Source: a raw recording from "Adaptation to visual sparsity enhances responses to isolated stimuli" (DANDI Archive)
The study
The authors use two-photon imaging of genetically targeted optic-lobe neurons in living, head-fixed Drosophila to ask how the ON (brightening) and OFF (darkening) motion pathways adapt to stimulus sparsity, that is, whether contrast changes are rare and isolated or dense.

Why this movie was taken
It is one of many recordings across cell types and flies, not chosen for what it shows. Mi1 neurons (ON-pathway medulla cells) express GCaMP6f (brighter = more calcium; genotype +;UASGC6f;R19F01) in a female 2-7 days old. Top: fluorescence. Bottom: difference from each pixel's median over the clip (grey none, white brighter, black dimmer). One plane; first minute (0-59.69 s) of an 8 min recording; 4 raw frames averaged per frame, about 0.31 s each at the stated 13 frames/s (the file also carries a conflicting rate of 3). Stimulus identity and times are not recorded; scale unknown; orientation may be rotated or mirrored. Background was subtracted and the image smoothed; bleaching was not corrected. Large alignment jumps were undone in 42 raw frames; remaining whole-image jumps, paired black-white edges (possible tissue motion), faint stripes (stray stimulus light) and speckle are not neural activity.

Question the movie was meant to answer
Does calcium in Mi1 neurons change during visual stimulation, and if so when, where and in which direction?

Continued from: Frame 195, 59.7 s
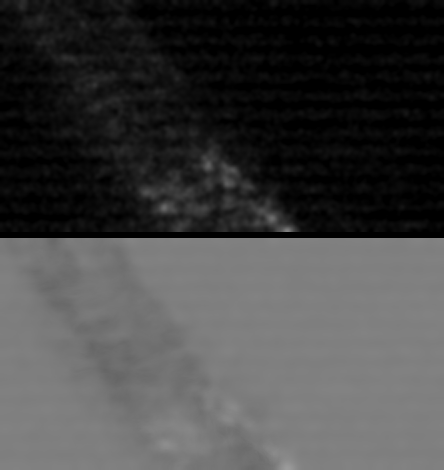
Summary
Mi1 cells carry the ON signal through the medulla, roughly one per column. From other work, brightening hyperpolarizes L1 and lifts inhibition from Mi1, which involves glutamate on GluClα and GABA on Rdl (PMC6845231); Mi1 then depolarizes, takes in calcium and excites T4. Here calcium surged across the band eleven times, usually to two to four times its median. The first two, at 0.3 and 4.3 s, were nearly simultaneous; the second followed the first stray display light at about 4.0 s. The other nine swept along the band in 0.2 to 0.6 s and alternated in direction: upper to lower end near 7.6, 20.0, 32.0, 44.5 and 56.5 s, lower to upper near 12.9, 25.3, 37.3 and 49.8 s. Each direction recurred every 12 s or so. Columns fell in about the order they rose, mostly within a second. A raised level from about 8 to 20 s underlay the early sweeps, and small local rises filled the gaps later. Upper and central columns ended as low as they were at 5.5 to 7 s, so bleaching explains little.

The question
Yes, calcium changes, mainly as brief rises that recur and travel along the band. The clearest evidence is 19.7-20.3, 24.9-25.5, 36.9-37.5 and 44.0-44.9 s. A second Mi1 fly, recorded over the same first minute, surges at nearly the same times (correlation 0.73 at zero lag; at most 0.44 for shifts beyond about 1.5 s), and its later sweeps mostly alternate too. A shared stimulus programme therefore almost certainly drives them, and an edge or bar moving back and forth is the simplest candidate. Stimulus identity, polarity and the effect of sparsity remain unrecorded, and the times assume 13 frames/s. Falls below the median do not prove inhibition below rest, because the median includes the raised period. Tissue shifts and blur make sizes uncertain, but shifts were as common away from surges (25% of steps) as near them (26%). The stray-light stripes, present after 4.0 s, did not track calcium.

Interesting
1. Alternating sweeps with gaps of about 5.3 and 6.8 s at mid-band suggest an object crossing retinotopic columns and returning. The lower end sees a shorter gap before the return from its side, as such a path predicts. Confidence is high that order alternates and moderate for the edge or bar. Replaying the logged stimulus and mapping each column's receptive field would test it.

2. Surges rode on a raised level from 8 to 20 s, in both flies, which then disappeared within a second. This could be a brighter background or an adaptation block of the protocol. Confidence is low to moderate. Stimulus logs, or the same sweeps on different backgrounds, would separate these.

3. The lowest-end varicosity flared while the rest of the band was quiet, so single columns can be driven alone, perhaps by small features in the scene. Confidence is low to moderate, because tissue shifts hid it at times. A calcium-insensitive red marker and local spots of light would test it.

